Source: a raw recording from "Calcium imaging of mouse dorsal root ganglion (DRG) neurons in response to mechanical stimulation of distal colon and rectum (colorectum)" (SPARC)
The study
Mouse colorectum, spinal nerves and dorsal root ganglia (DRGs, T12 to S1) are removed together and kept in warm Krebs solution. The colorectum is stimulated by distension, mucosal shear and then chemicals, while sensory neurons are imaged, to characterise colorectal afferents and where they lie.

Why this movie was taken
It is one of many recordings surveying ganglia and stimuli. It shows the L6 DRG of mouse 20200206 (female, 16.7 weeks, saline group). The file name indicates mucosal shear (fluid flow along the colorectal lining); onset times are not recorded. VGLUT2 neurons express GCaMP6f (brighter when calcium rises); widefield. Only a small share of a ganglion's neurons serve the colon. Top: fluorescence, reduced in size. Bottom: same field, aligned, showing each spot's rise over baseline relative to its surroundings (black none, white 6%), lightly smoothed in space and time. It hides field-wide changes; focus shifts, movement or debris can light it up, and rings or crescents are probably dust. 175 frames, 0 to 34.8 s, one in 12 of 2100 kept, so brief events can be missed. Scale not recorded; the record's frame rate does not fit this file.

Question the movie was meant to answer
Do any neurons in this ganglion change calcium during the recording, and if so, where and when?

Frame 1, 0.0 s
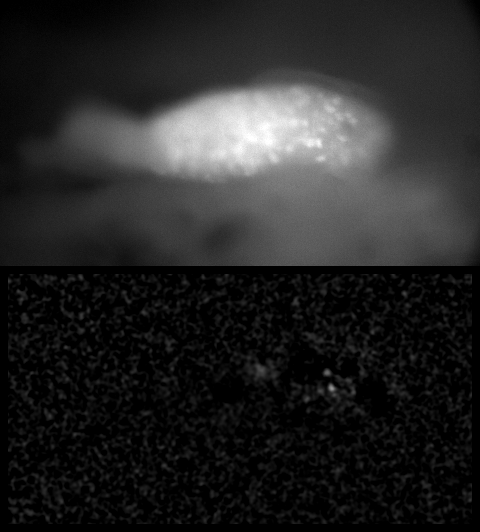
The L6 dorsal root ganglion holds the cell bodies of sensory neurons, each sending one axon branch out through the spinal nerve and another toward the cord. Here they form a packed oval that narrows at one end into a dimmer nerve or root, while single somata stand out best toward the opposite end. VGLUT2, a vesicular glutamate transporter, marks most DRG neurons, including nociceptors, so GCaMP6f labels far more cells than the few that serve the colon.

Flow along the mucosa should deform afferent endings in the colorectal lining and open mechanically gated channels. In sensory neurons generally, the resulting spikes travel to the ganglion and can invade the soma, where voltage-gated calcium channels admit calcium and GCaMP6f brightens within a fraction of a second, then fades more slowly. A shear-sensitive neuron should therefore flash as an isolated soma.

Most of the ganglion now shows no local calcium rise. The bright somata in the fluorescence view need not be active, since resting brightness also reflects indicator level and focus. Two soma-sized spots among the well-resolved cells sit modestly above baseline, perhaps from ongoing or decaying activity, though slight movement could mimic this. The broader, fainter patch mid-ganglion is more likely out-of-focus light or drift than one neuron.

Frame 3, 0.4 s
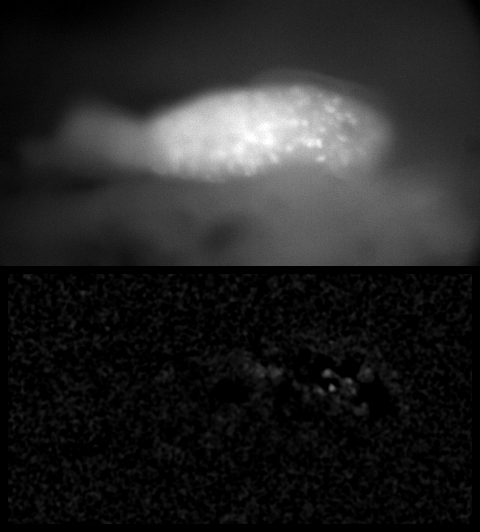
No neuron has clearly begun a new calcium response. The same two somata among the well-resolved cells stay modestly above baseline without the abrupt climb expected from a fresh burst of spikes. Their persistence makes random noise unlikely, but it doesn't separate sustained or slowly clearing calcium from a small displacement of bright cells.

Faint signal also appears around a neighbouring soma and in patches toward the rounded end of the ganglion, while adjoining areas stay below their local reference or spread. Such paired gains and losses across many neighbours fit slight tissue movement or a focus change better than several afferents firing together, since the fluorescence view shows no soma brightening distinctly. The diffuse mid-ganglion patch widens rather than resolving into a cell, which supports the earlier reading of drift or out-of-focus light.

A shear response is therefore not established, and fluid flow may not have started yet.

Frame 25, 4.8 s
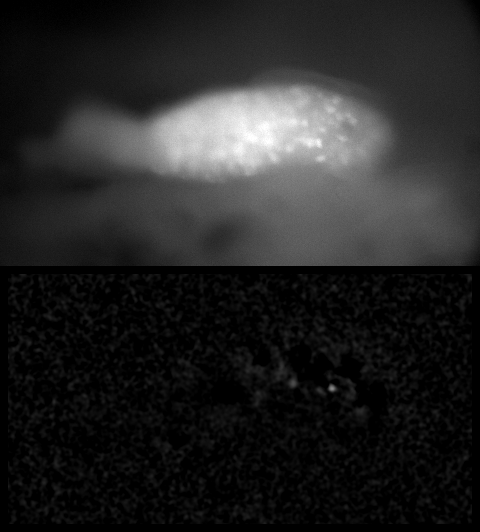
The two somata that stood above baseline have parted ways. One keeps a nearly steady signal throughout, while its neighbour fades over about four seconds and is lost in the background by 4.8 s. Such a fade could be calcium being pumped out of the cytosol after earlier firing, though it is slow for GCaMP6f after a brief burst. The crescent of signal beside the pair strengthens and then weakens too, so a small focus or position change probably contributes. The steady soma may be tonically active, but a bright cell slightly displaced from its baseline position would look the same.

Toward mid-ganglion, a compact soma-sized spot gradually emerges, clearest in the last second. It is a candidate for a slowly rising neuron, but it is faint and lies beside the shifting diffuse patch. No soma shows the abrupt, isolated rise expected of a strong shear-evoked burst.

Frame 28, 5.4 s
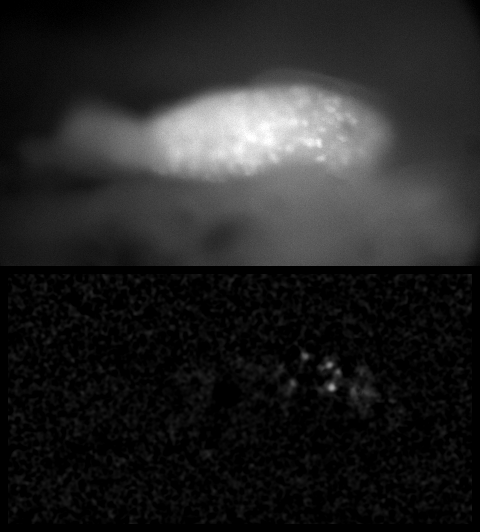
Several neurons begin to take up calcium together, probably because mucosal flow has started to bend their endings. Three soma-sized spots among the well-resolved cells rise faintly from 5.2 s and clearly by 5.4 s: the uppermost soma, one of a close pair and a cell just below them. The uppermost and paired somata gain nearly 5% over their surroundings within about 0.4 s, which suits spikes invading the soma and admitting calcium. A shared stimulus could recruit several afferents at once.

Movement is the main alternative, because these cells had sat below their local reference and a broad patch toward the rounded end turns from loss to gain at the same moment. However, the ganglion has not measurably shifted yet, so a jolt passed along the nerve does not explain the onset. The diffuse patch could be deeper active neurons, scattered light or some refocusing.

The previously steady soma stays elevated. The mid-ganglion candidate stops climbing and blurs, so it is not yet part of this recruitment.

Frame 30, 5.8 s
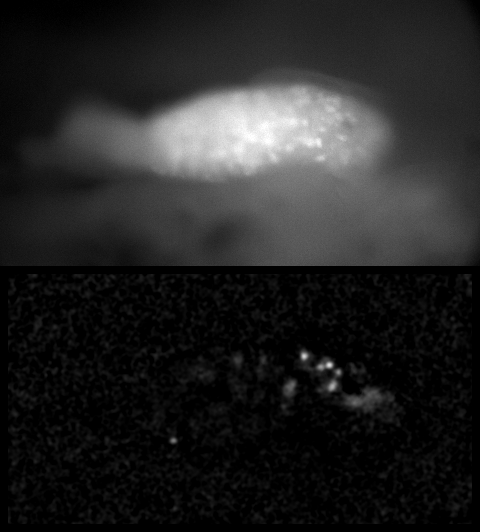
More neurons join the calcium rise, and those that began it keep accumulating. A soma near the ganglion's margin, toward the nerve-like narrow end, is barely detectable at 5.6 s and a compact spot by 5.8 s, about 5% above its surroundings. It lies far from the well-resolved cells and its own neighbours stay quiet, so spikes reaching this soma explain it best.

The uppermost well-resolved soma climbs to about 10%, and the second member of the close pair now separates beside the first. These rises were well under way before the ganglion moved: its first shift comes only at 5.8 s and is under a twentieth of a soma's width. That makes displacement a poor explanation for the group, and recruitment of several afferents by a common stimulus a better one.

The tissue beside them drops below its reference at 5.8 s while the patch toward the rounded end strengthens. This gap may be something crossing the light path, and rising cells also raise the local reference against which their neighbours are judged. The link to flow remains a guess, since its onset is not recorded.

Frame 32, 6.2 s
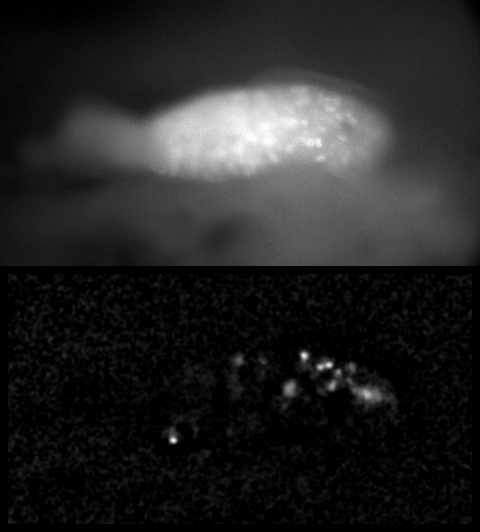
Several neurons now fire together, each building calcium at its own pace. The soma at the ganglion margin climbs fastest, from about 5% to nearly 12% above its surroundings between 5.8 and 6.2 s, while staying compact. Calcium entering faster than it is cleared during a spike train fits this. The ganglion's small shift peaks at 6.0 s and partly reverses by 6.2 s, yet the soma keeps brightening, so movement is not driving it. A faint extension beside it may be scattered light.

Among the well-resolved somata, the uppermost holds near 10%, the close pair reaches about 6 to 8%, and the soma below them weakens. Such independent courses suit separate neurons. In another recording of this ganglion at the same focal plane, under probable graded distension, the uppermost soma and the pair brighten in four separate steps, as colorectal afferents should. They are therefore probably colonic neurons responding here too.

The diffuse patch toward the rounded end condenses, perhaps from deeper active cells or a focus effect. The mid-ganglion patch strengthens but stays blurred.

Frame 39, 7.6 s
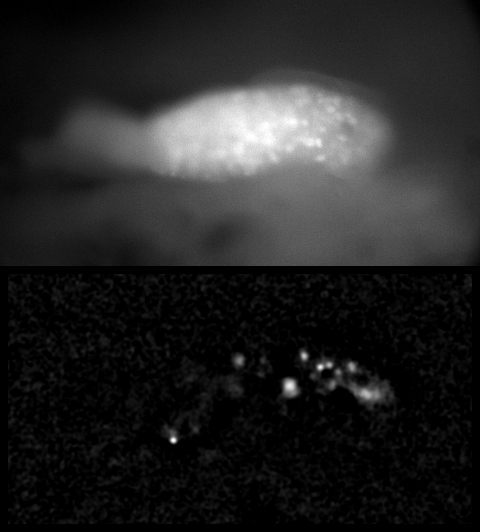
A mid-ganglion neuron joins the response late and builds calcium gradually. Its soma climbs from about 2% above its surroundings at 6.2 s to 5% at 7.6 s, condensing into a compact, strong spot. This slow rise fits calcium accumulating during sustained firing rather than one brief burst, and it revives a cell I had called a blurred patch.

The soma at the ganglion margin stops climbing and holds a plateau near 11 to 12%, with only its very centre at the display ceiling. The ganglion returns almost to its earlier position during this time without lowering that plateau, so a displaced bright cell is unlikely. Continued firing, with entry balanced by removal, fits better.

The well-resolved somata also follow separate courses: the uppermost stays near 9 to 10%, one member of the close pair rises further as the other eases, and a soma nearer the rounded end grows. Refocusing should change them alike. Gaps beside the pair and in the diffuse patch remain, but part of these losses is expected where active neighbours raise the local reference. Several afferents are probably firing together, although the timing of mucosal flow is unknown.

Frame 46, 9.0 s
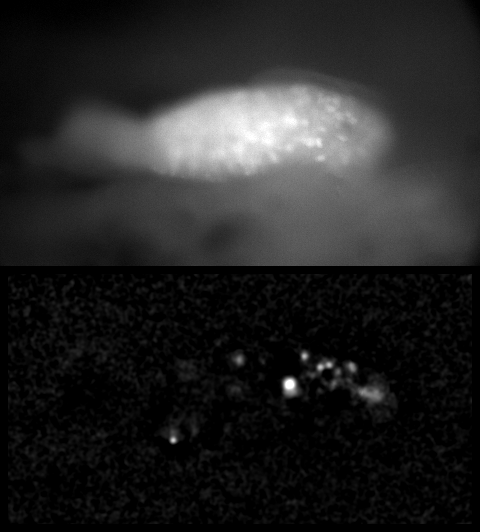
A mid-ganglion neuron keeps accumulating calcium, then settles on a plateau, alongside several other active cells. Its soma begins to clip the 6% display ceiling at about 7.8 s, and in the fluorescence view it visibly brightens beside a soma that was already bright at rest. The rise levels off near 7% above its surroundings by about 8.2 s and holds to 9.0 s. A build-up over about two seconds followed by a plateau suggests sustained firing, with calcium entry first exceeding and then matching removal. A dimmer fringe along one side may be a deeper cell or scattered light.

The soma at the ganglion margin falls from about 11% to 7% between 7.6 and 9.0 s. This fits calcium clearance as firing slows, though the faint signal beside it fades too.

The uppermost soma and the close pair hold nearly steady at about 9% and 5 to 7%, as sustained firing would produce. The patch toward the rounded end weakens and spreads, so its source is less clear. Whether mucosal flow drives these neurons cannot be shown without its timing.

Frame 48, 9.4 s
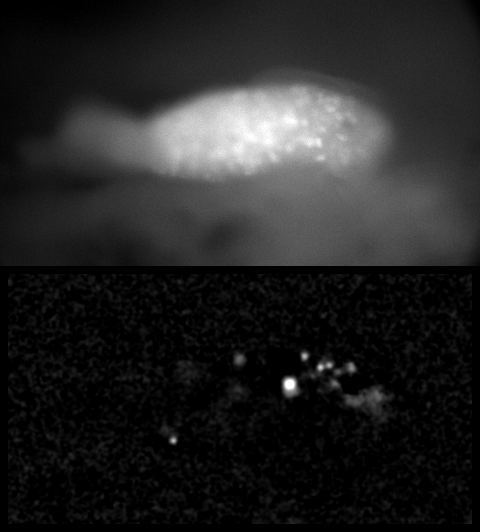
The mid-ganglion neuron keeps its calcium high, and its independence from the tissue around it strengthens the case for real activity. Its fluorescence stays near 7% above its surroundings from 9.0 to 9.4 s, so the plateau is real and not merely clipped at the display ceiling, and its outline stays put while the diffuse patch toward the rounded end breaks up and reshapes. Sustained firing that balances calcium removal fits best.

The uppermost soma and the close pair also hold nearly steady, even as the sharply bounded loss beside the pair fills in and another opens closer to the rounded end. Their constancy while the gap moves suggests that these neurons too are holding raised calcium. A gap that relocates within 0.4 s is unlikely to be a neuron losing calcium. It could be local refocusing or something drifting across the light path.

The soma at the ganglion margin stays compact near 7 to 8% while the haze beside it fades, so its firing has probably slowed but not stopped.

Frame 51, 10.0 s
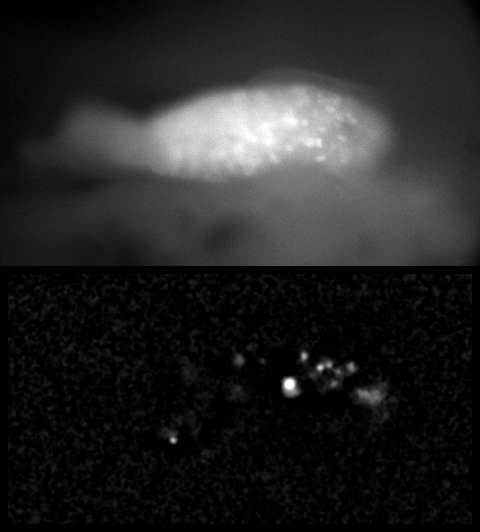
The mid-ganglion neuron still holds its calcium high, now for about two seconds since it reached the display ceiling, and no other soma clearly starts a response. A brief burst would normally let GCaMP6f begin fading within this time, and the fluorescence stays near 7% above its surroundings, so continued firing fits better. The dim fringe on one side also persists, perhaps from a second, deeper cell.

The other active neurons hold too: the uppermost soma near 9%, the close pair near 4 to 7% and the margin soma near 8%. Across about 80 somata bright enough to follow, the median change since 7.6 s is close to zero. Refocusing the whole ganglion should alter many resting cells, so calcium in a small subset is the better explanation. The margin cell's halted decline suggests slower but continuing firing.

The tissue toward the rounded end changes instead. The diffuse patch contracts away from the well-resolved somata between 9.6 and 10.0 s, and the gap beside them shifts and loses its sharp edge. That is probably a local optical or focus effect.

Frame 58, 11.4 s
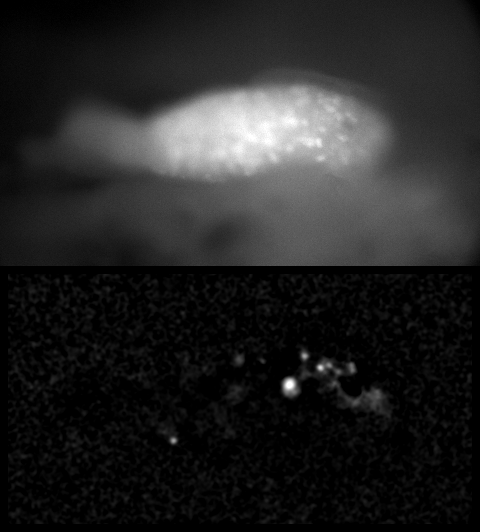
The mid-ganglion neuron begins to lose calcium after about 2.5 to 3 s at the display ceiling. Its signal falls from roughly 7% above its surroundings at 10.0 s to 5% at 11.4 s, and its clipped core shrinks gradually while the soma stays in place. Slowing spikes would let calcium pumps outpace entry, and such a gradual fall is plausible for GCaMP6f after prolonged firing. The decline is still partial, so continued fading would complete the transient.

Toward the rounded end, a sharply bounded round loss appears between 11.2 and 11.4 s, cutting into the signal of the nearest soma while the diffuse patch bends around it. Neurons would not lose calcium together that abruptly, so something crossing the light path or local refocusing is likelier.

One of the close pair holds near 7 to 8% and the uppermost soma eases only slightly, which suggests that their firing continues. The margin soma dims only slightly. No other neuron clearly starts responding.

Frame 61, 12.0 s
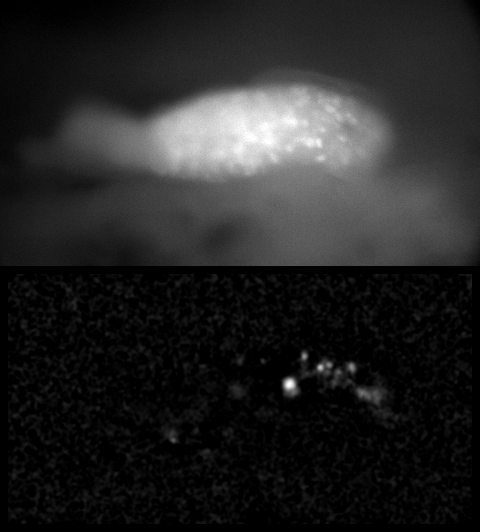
The soma at the ganglion margin ends its response while the mid-ganglion neuron keeps its calcium high. The margin cell falls from about 7% above its surroundings at 11.4 s to 3% at 12.0 s, most of it in the last step. Calcium clearance after firing stops fits this. The ganglion does shift back slightly at about 11.6 s, but this soma was bright earlier at the same position, so movement alone does not account for the loss. The faint smudge and small loss left beside it are probably a minor optical effect.

The mid-ganglion neuron pauses in its decline, staying near 5% in place through 12.0 s. Slower firing could briefly balance removal at this level. Its fringe becomes one-sided again and so may have a separate, deeper source.

Around 11.8 s the round loss toward the rounded end vanishes and the soma beside it regains a compact outline, as expected if something had briefly covered it. The uppermost soma and one of the close pair persist near 8% and 7%, and no new neuron clearly responds.

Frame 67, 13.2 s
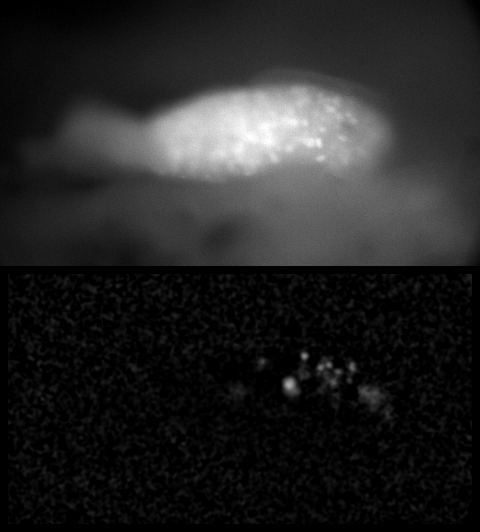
Several neurons now lose calcium, as they would if a shared stimulus had ended or their endings had adapted. The mid-ganglion neuron fades from about 5% to 3% above its surroundings between 12.0 and 13.2 s and comes off the display ceiling, while its soma stays in place. With its rise over about two seconds and its plateau, this completes a real transient, in which pumps and exchangers outpace entry as firing slows. The fringe fades less than the core, so it probably has a separate source, perhaps a deeper cell.

The soma at the ganglion margin falls to background by about 12.6 s, ending a rise that lasted about six to seven seconds.

Among the well-resolved somata, one of the close pair drops from about 7% to 4% and its partner also dims, while the uppermost still holds near 8%. Unequal rates suit neurons that stop firing or clear calcium at different times. The ganglion is almost still, so displacement does not explain the fall. A faint new spot nearer mid-ganglion by 13.0 to 13.2 s, and small spots sharpening below the pair, could reflect slight refocusing.

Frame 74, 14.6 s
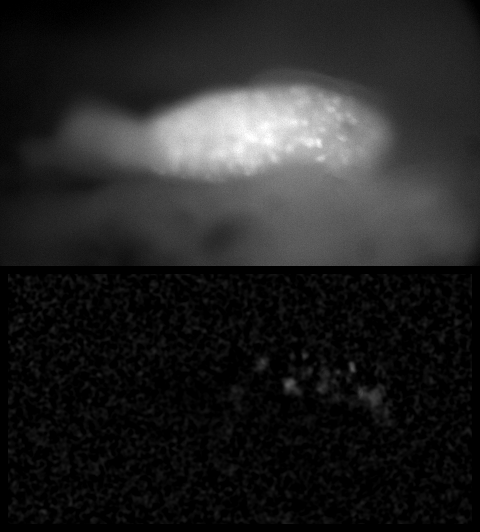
The neurons that fired together continue to clear calcium. The mid-ganglion soma dims from about 3% to 2% above its surroundings between 13.2 and 14.6 s, until it is little brighter than the fringe beside it. The residual signal stretches toward that fringe, so part of it is probably out-of-focus light.

The close pair fades almost to baseline by about 14 s, and the uppermost soma, the closest to the mid-ganglion neuron, declines more slowly and loses most of its local spot by 14.4 s. The ganglion barely moves meanwhile, which makes settling tissue a poor explanation. Separate neurons clearing calcium after a shared stimulus has ended fits better, with different rates reflecting how long each kept firing or how fast it removes calcium. Some blurring of the cluster may still come from focus.

One soma toward the rounded end persists, as does the diffuse patch, so not every local signal follows this common decay. No neuron clearly starts a new response.

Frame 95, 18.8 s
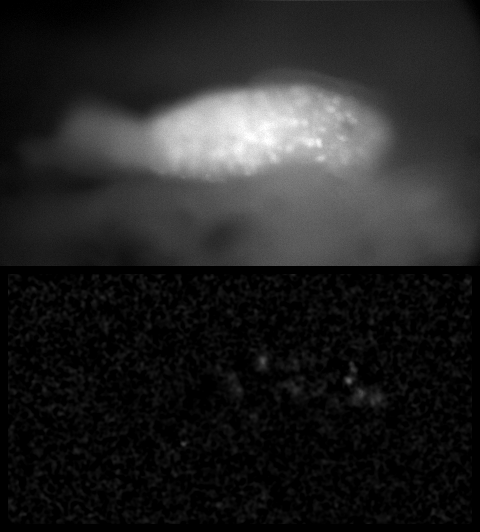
The mid-ganglion neuron loses its remaining calcium signal, fading from a compact soma at 14.6 s to weak haze by 18.8 s. This finishes its decay, as expected if firing has slowed and pumps are clearing calcium. What remains lies mainly over the former fringe, so a displaced or deeper source still contributes. The tail is long for GCaMP6f unless some firing continued, though the uncertain frame rate limits any reading of kinetics.

The soma nearer the narrow end that was faint at 14.6 s stays in place and brightens slightly by 18.0 to 18.8 s. Another small spot slowly emerges at the margin, close beside the soma that responded there earlier but distinct from it. Either could be slow calcium build-up, but the changes are small and have no abrupt onset.

Toward the rounded end, a small spot beside the persistent soma returns by 15.2 s, dims around 16.8 s and is strong again at 18.8 s, while its neighbour weakens. Repeated firing is possible, but the adjoining patch keeps splitting and merging, so shifting focus fits better. No clear new response to shear is established.

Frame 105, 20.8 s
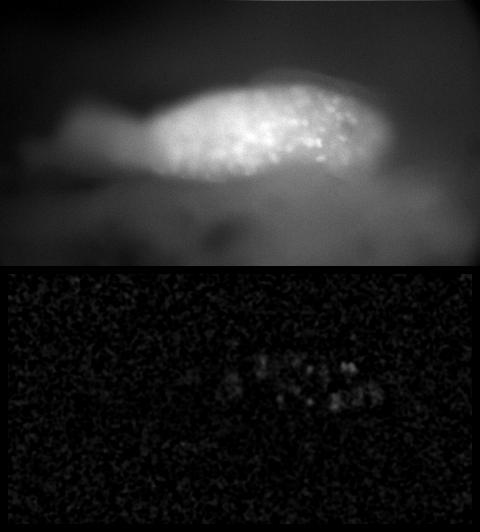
Several well-resolved somata gain weak local signal one after another, but this looks more like small focus changes than a wave of shear-evoked firing. Beside the rounded end, the signal passes from one spot to its neighbours: the brightest at 18.8 s fades by 20.8 s, while the soma next to it strengthens by 19.4 s and resolves into two adjoining spots. Separate neurons could fire in turn, yet the ganglion itself hardly moves, so a local focus effect between touching cells is the likelier alternative.

An isolated soma between this cluster and mid-ganglion emerges at about 19.8 s and is clear by 20.2 s, then eases only slightly by 20.8 s. Its gain is just 2 to 3% over its surroundings, too weak to call a transient. A second small soma, nearer the opposite margin, begins to rise from about 20.2 s and is still climbing at 20.8 s, which suits calcium build-up but needs time to judge.

Mid-ganglion, only haze persists, so no second transient is evident there.

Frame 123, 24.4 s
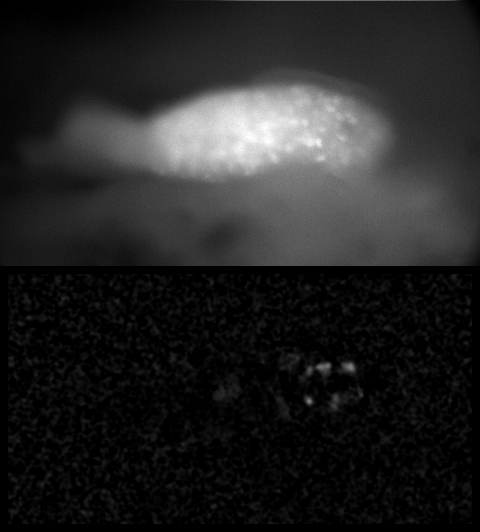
One well-resolved soma toward mid-ganglion gains local signal and then holds it, making it the best neuronal candidate of this interval. It is already visible at 20.8 s, climbs to a compact spot about 4% above its surroundings by about 22.4 s and stays in place through 24.4 s while its neighbours rearrange. Calcium entry during sustained firing could produce this, with pumps balancing entry on the plateau. The same position also brightens once in the probable distension recording of this ganglion, which favours a real neuron over a chance offset. It lies close to the brightest resting somata, however, and no decay is visible yet.

The close pair that responded earlier gains signal again, first as an elongated blur from about 22.6 s. This climb is slow and runs alongside a gradual drift of the ganglion, so displacement may contribute more than it did to their first, abrupt rise. The pair of spots nearer the rounded end smears by 21.4 s, nearly vanishes at 22.0 s, then returns broader, which fits shifting focus. The mid-ganglion haze persists without a second transient.

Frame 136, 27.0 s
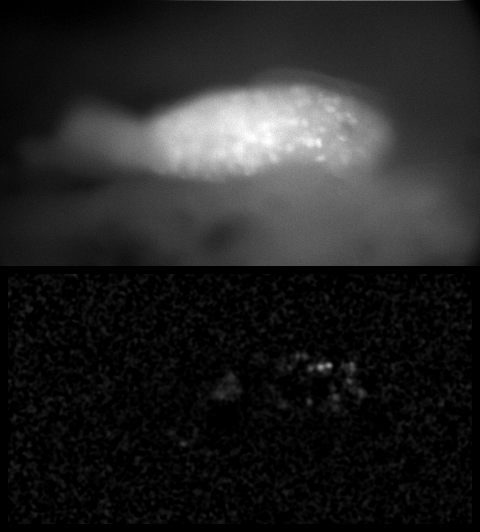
The soma I favoured at 24.4 s, toward mid-ganglion, now loses its local signal, giving it the decay it lacked. It holds in place until about 26.2 s, then fades to a faint spot by 27.0 s. A rise, a plateau of a few seconds and a fall over less than a second fit calcium being cleared once firing stops, and much of the fall comes before the ganglion shifts.

Its neighbours follow other courses. The broad spot across the cluster resolves into a row of distinct somata, two of them the close pair that responded earlier, and this row strengthens until about 26.8 s. The ganglion drifts slowly in the same period and shifts back between 26.6 and 27.0 s, so renewed firing cannot be separated from movement here. The soma toward the rounded end dims near 25.6 s, recovers, then breaks up among new small spots by 27.0 s.

The mid-ganglion haze strengthens into a patch too broad for one soma, with a new area of loss beside it, so tissue shift is likelier than a second transient there. The faint spot at the margin toward the narrow end stays low and nearly constant.

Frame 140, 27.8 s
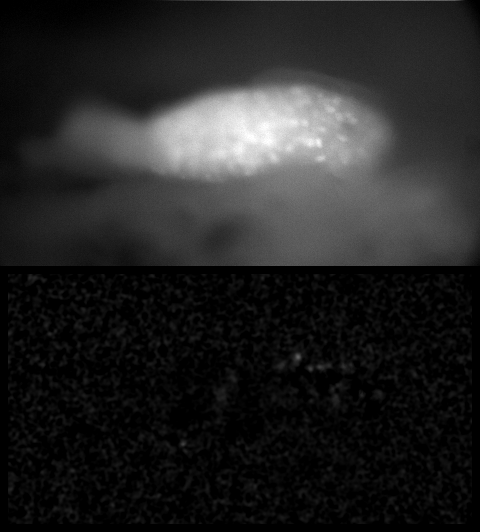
One soma gains local signal while most of the field loses it, making it a new but weak candidate for calcium entry. It lies just beyond the row of three somata, on the mid-ganglion side. Two faint spots there at 27.0 s give way to one by about 27.4 s, which brightens into a compact spot by 27.8 s. Spikes invading this soma could raise calcium that fast, but the ganglion has just shifted back and the neighbours against which this cell is judged are dimming, so its gain could be only relative.

The three somata in the row dim together, as do the spots toward the rounded end and the broad mid-ganglion patch, which also thins. Neurons could clear calcium together after a shared stimulus, but diffuse tissue fading with them favours the ganglion settling back toward its baseline position.

The faint spot at the margin toward the narrow end stays in place throughout, and it neither climbs nor decays clearly.

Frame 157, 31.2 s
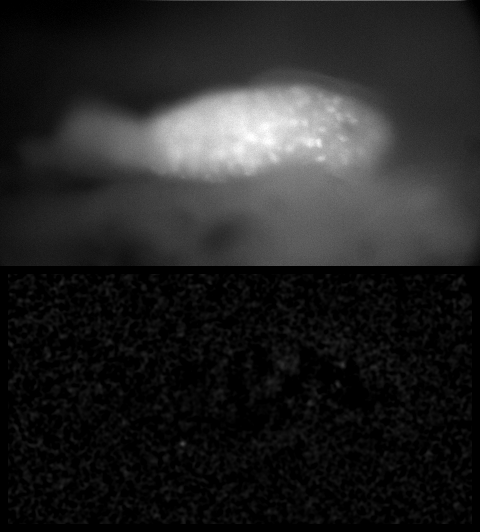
Most neurons lose what local calcium signal they had, and none clearly starts a response. The soma I proposed at 27.8 s dims by 28.4 s and is lost by 29.0 s. A fall this fast could be calcium clearance after brief firing, but the row of somata beside it fades just as quickly and areas of loss then open among the well-resolved cells. A broad, blurred patch returns close to the former candidate, strongest around 30.0 to 30.6 s, then thins by 31.2 s. Neurons stopping their firing would not produce these gaps and patches, so tissue shift or refocusing remains likelier and that candidate weakens.

The small spot at the margin toward the narrow end behaves differently. It stays compact and in place throughout, brightening slightly near 30.0 to 30.6 s and then easing. Its independence from the cluster could mean low, sustained calcium in one neuron, but without a sharp onset or full decay, a small fixed offset is equally plausible.

